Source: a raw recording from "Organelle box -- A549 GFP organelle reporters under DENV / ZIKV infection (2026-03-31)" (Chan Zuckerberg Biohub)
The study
Live A549 human lung adenocarcinoma cells, each well carrying one GFP-tagged organelle marker, were imaged in 3D by spinning-disk confocal every 6 h, either uninfected or after addition of Dengue or Zika virus.

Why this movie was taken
It is one field of the Zika well D1, one of nine filmed there with this marker; Dengue and uninfected wells were filmed the same way for comparison. It was not chosen for what it shows. Left: GFP-SEC61B, marking the endoplasmic reticulum, as a maximum projection that may not span the cells' whole depth, shown with gamma 0.7 and fixed contrast; the brightest parts can saturate. Right: label-free phase, one plane, same field. Scale 0.352 µm per pixel. Only four frames, at 0, 6, 12 and 18 h after the first; filming began a few hours after virus was added, exact delay and dose not given. No channel reports which cells are infected. Cells can move, divide or detach unseen between frames. Bleaching, drift and focus are not corrected.

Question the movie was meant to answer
In a well given Zika virus, do the distribution and brightness of the ER marker and the cells' shape and number change over 18 h, and in which cells?

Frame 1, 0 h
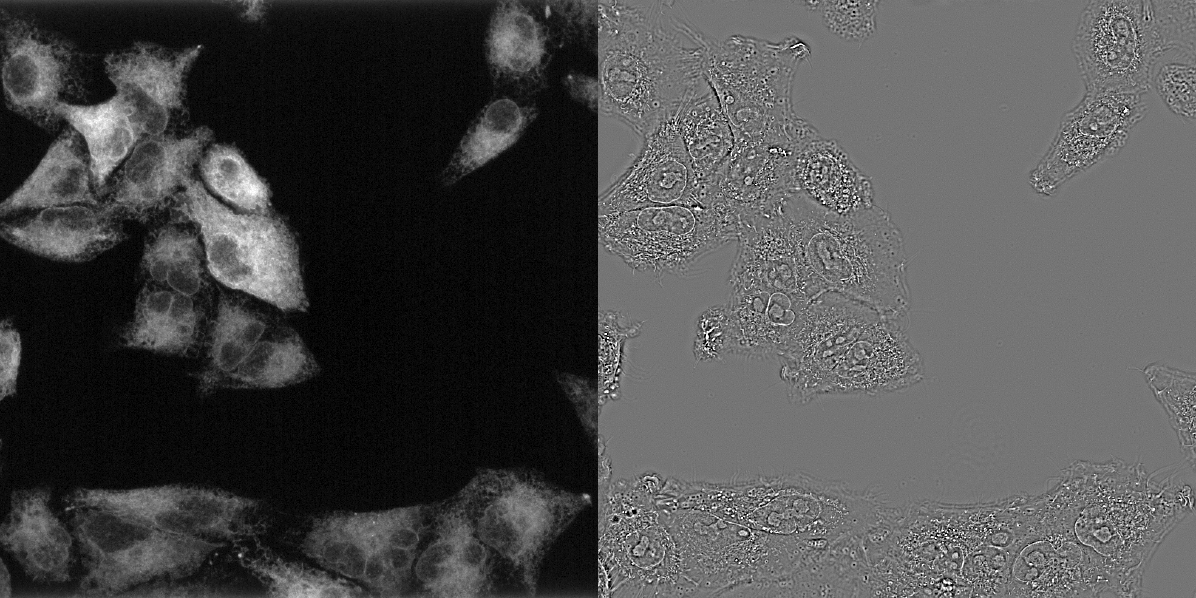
These A549 lung epithelial cells carry GFP on SEC61B, a subunit of the Sec61 channel through which ribosomes thread new secretory and membrane proteins into the ER. The ER is one continuous membrane: nuclear envelope, dense perinuclear sheets and a peripheral network of tubules. Zika depends on it. In other work, its RNA genome is translated there as a single polyprotein, and viral proteins bend ER membrane into replication pockets, often gathered beside the nucleus, where virions also bud. The experiment asks whether such remodelling, or cell damage, becomes visible here.

At this first time point, the cells look largely intact. They are spread in islands separated by bare substrate, with nucleoli and granular cytoplasm visible in phase. SEC61B outlines nuclei, fills the perinuclear cytoplasm and thins into a lacy mesh at cell margins. Several cells have lobed or apparently multiple nuclei, which may reflect the aneuploid line rather than virus.

Marker level already differs widely between neighbours. The brightest cells, including a compact oval one with a strong perinuclear ring, probably express more reporter or are thicker. A few hours after exposure, any infected cells are probably at entry or early translation, so brightness cannot identify them. This frame is a baseline, though not a pre-virus one.

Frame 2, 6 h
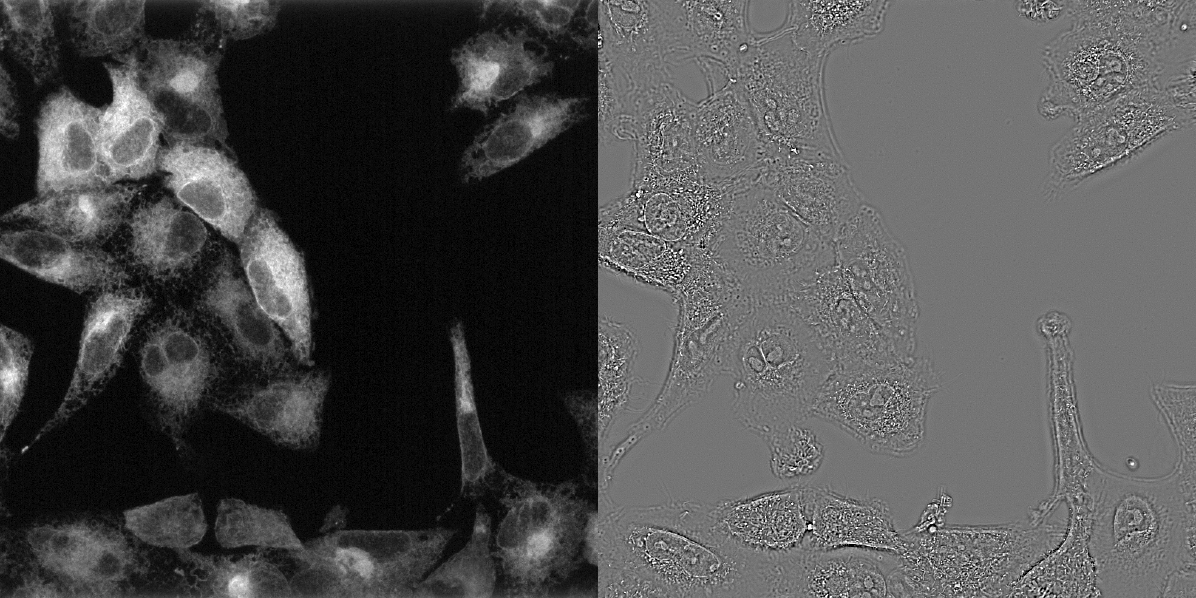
Some cells have now gathered ER beside the nucleus. Compact SEC61B-rich patches, scarcely evident at 0 h, stand out in two cells of the upper island, one at its left edge, the upper-right pair and several along the lower border; the largest are already 9-10 µm across. Beyond these patches a lacy tubular network persists, so the ER is redistributed rather than lost. This fits the dense perinuclear ER, rich in viral RNA, described around Zika replication sites in other work (PMC7708840), making these cells candidates for infection. ER crowding around the centrosome and Golgi, local cell thickness or a different depth sampled could also contribute, but uninfected fields filmed the same way show no comparable patches at this time.

The brightest cells instead keep fairly even cytoplasmic signal with crisp nuclear rims, so here the rearrangement is not simply a result of high reporter level.

The cells remain mostly spread and motile: the islands have reshaped, and one very narrow cell, its nucleus stretched inside it, reaches from the lower border into bare substrate. Two compact neighbours at the lower border, with fine, even ER and a small phase-bright dot between them like a midbody, are probably recent daughters, though no division was captured. Widespread rounding or loss is not evident.

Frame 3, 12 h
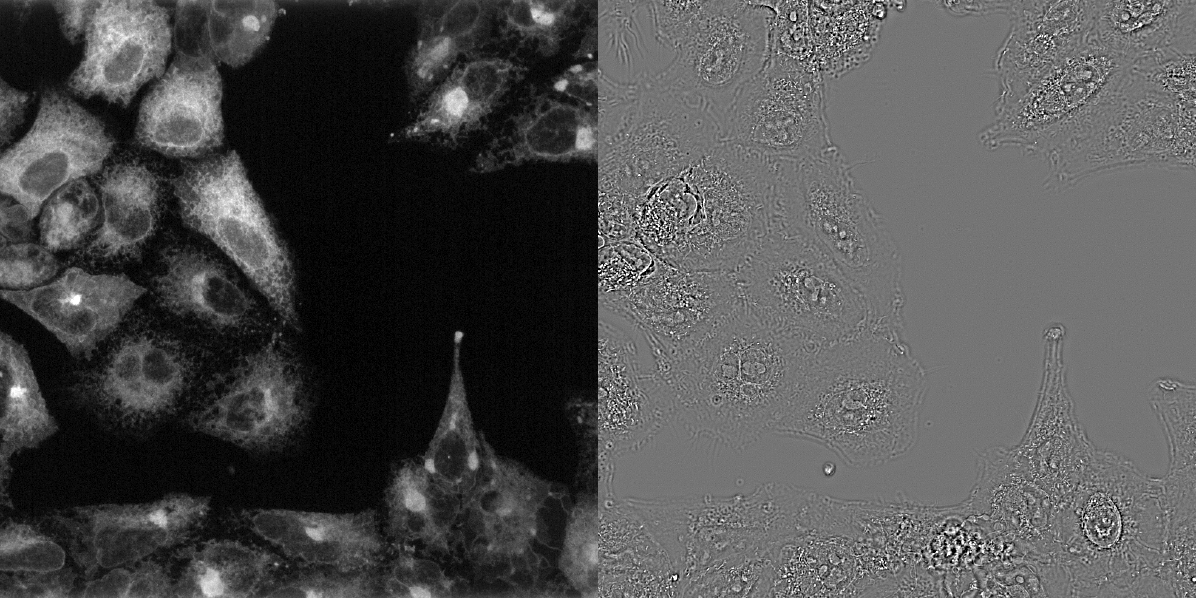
ER gathering beside the nucleus has advanced and spread to more cells. Intense juxtanuclear bodies now occupy the upper-right group, where dense patches were already present at 6 h, the lower border, a cell at the top edge and two cells at the left. A central cell has tightened a diffuse patch into a crescent against its nucleus, and the one below it has a narrow band. Progressive condensation in many cells makes chance overlap or sampling depth less likely. It fits other work on Zika-infected A549 cells, in which replication membranes and modified ER cluster to one side of the nucleus at the microtubule-organizing centre (PMC13288479), though virus itself is not seen.

The response is uneven. The binucleate cell and the brightest cells still lack a compact body and keep a reticular ER; they may be uninfected, at an earlier stage or responding differently.

Two cells at the left of the island are compact, with dark, vacuole-like gaps in their ER and dark crescents around the nucleus in phase, perhaps early stress. A coarse, blebbed mass has appeared on the lower border and may be a dying cell or its remains. The narrow cell has broadened around its nucleus, which is now flanked by several bodies. Most cells remain attached and spread, so ER reorganisation precedes any widespread cell loss here.

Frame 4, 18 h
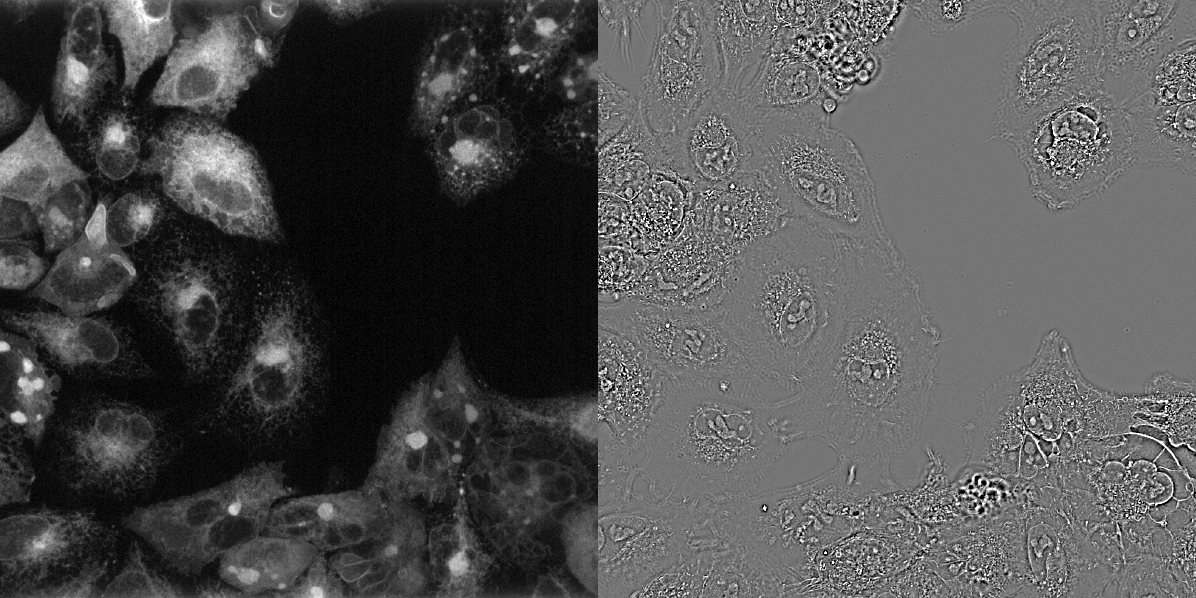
ER condensation continues and reaches new cells. The crescent and narrow band seen in two central cells at 12 h have grown into SEC61B masses about 8 µm across against their nuclei. Several small cells in the left island now have similar ones, and the binucleate cell has begun gathering ER beside its nuclei. This suggests that some earlier differences were timing, perhaps staggered infection.

Elsewhere the bodies have rounded and multiplied, most strikingly at the left edge. Upper-right cells also contain scattered SEC61B puncta, either fragments or small new ER clusters. In some lower-border cells and one left-island cell, the cytoplasm between bodies looks smoother, and bright-edged plates or teardrops have appeared, possibly stacked ER, or folded cell margins for some.

Large, smooth-edged compartments in phase, around a nucleus at the upper right and at lower right, suggest vacuolation. Thin SEC61B lines follow their edges, as expected if ER has swollen, though ER pressed around another vacuole could look the same. In other work Zika swells ER into vacuoles before a paraptosis-like death (reviewed in PMC6971992). A blebbed cluster beside the upper island may be a dying cell, and a similar mass persists on the lower border.

The brightest cells mostly keep reticular ER, and most cells remain attached. Uninfected fields at this time have no comparable set of bodies or vacuoles, which favours infection as the cause.

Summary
SEC61B marks the ER, the continuous membrane where cells make secretory and membrane proteins. In other work, Zika uses this membrane to translate its genome and build replication pockets. At 0 h, already a few hours after virus addition, these A549 cells held ER as nuclear rims, perinuclear cytoplasm and peripheral mesh. By 6 h, several cells had gathered ER into patches beside the nucleus, some already dense and 9-10 µm across. By 12 h, many cells at the upper right, lower border and left carried intense bodies, and two central cells a crescent or narrow band. By 18 h, those central cells had larger masses, small left-island cells had joined them, some bodies were rounder and more numerous, and upper-right cells contained scattered puncta. Large phase compartments edged by SEC61B at 18 h, and blebbed masses on the lower border from 12 h and by the upper island at 18 h, suggested late damage in a few places. The brightest cells mostly kept reticular ER. Cells went on spreading and rearranging, and most stayed attached. This order fits staggered infection concentrating replication membranes, but which cells are infected is inferred.

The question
The movie answers partly. ER distribution clearly changes: dense SEC61B patches cover about 40 µm² of the field at 0 h, then about 280, 520 and 830 µm², while two uninfected fields stay at or below about 40 µm² throughout. Two other Zika fields and a Dengue field also develop dense juxtanuclear ER, so the change goes with virus addition and is not unique to Zika. Local marker brightness is high in the bodies, a few of which saturate; a change in total marker per cell is not established. The responders here are mostly cells of low to moderate marker level. Shape changes are mainly ordinary spreading and motility, with possible vacuolation and two possible dying clusters, though occasional blebbed cells occur in uninfected fields too. No widespread loss is evident, though cells cross the field edges. Individual infected cells cannot be told without a viral label.

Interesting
1. The brightest cells in this field mostly keep reticular ER, though one at the top edge has a thick perinuclear arc. This is not a rule for the well: in another field, the brightest neighbouring pair, less bright than the brightest cells here, formed bodies by 6 h. High reporter level may therefore not protect; these cells may be uninfected or delayed, or diffuse signal may hide small bodies. Confidence is low, as such cells are few. Sorting cells by GFP before infection, then staining for viral envelope or NS3, would test this.

2. Patches give way to rounded bodies, several per cell at the left edge by 18 h, and smooth-looking cells gain bright-edged inclusions, also seen in other Zika fields. In other work, Zika ER clusters rich in viral proteins and double-stranded RNA grow and merge beside the nucleus (PMC10754076), so the multiple bodies could be unmerged clusters. Stacked ER promoted by the tagged protein is another possibility, but the tag alone does not make such bodies in the uninfected fields. The change of form is fairly certain across the population, its nature is not. Double-stranded RNA staining, correlative electron microscopy and photobleaching would distinguish these.

3. Large smooth-edged compartments appear in phase at 18 h, around an upper-right nucleus and at lower right, with SEC61B along their edges. They may be swollen ER preceding death, or other vacuoles with ER pressed around them. Confidence in ER origin is moderate, in its link to death low. Faster imaging with lumenal ER, endolysosomal and death markers would show their origin and outcome.

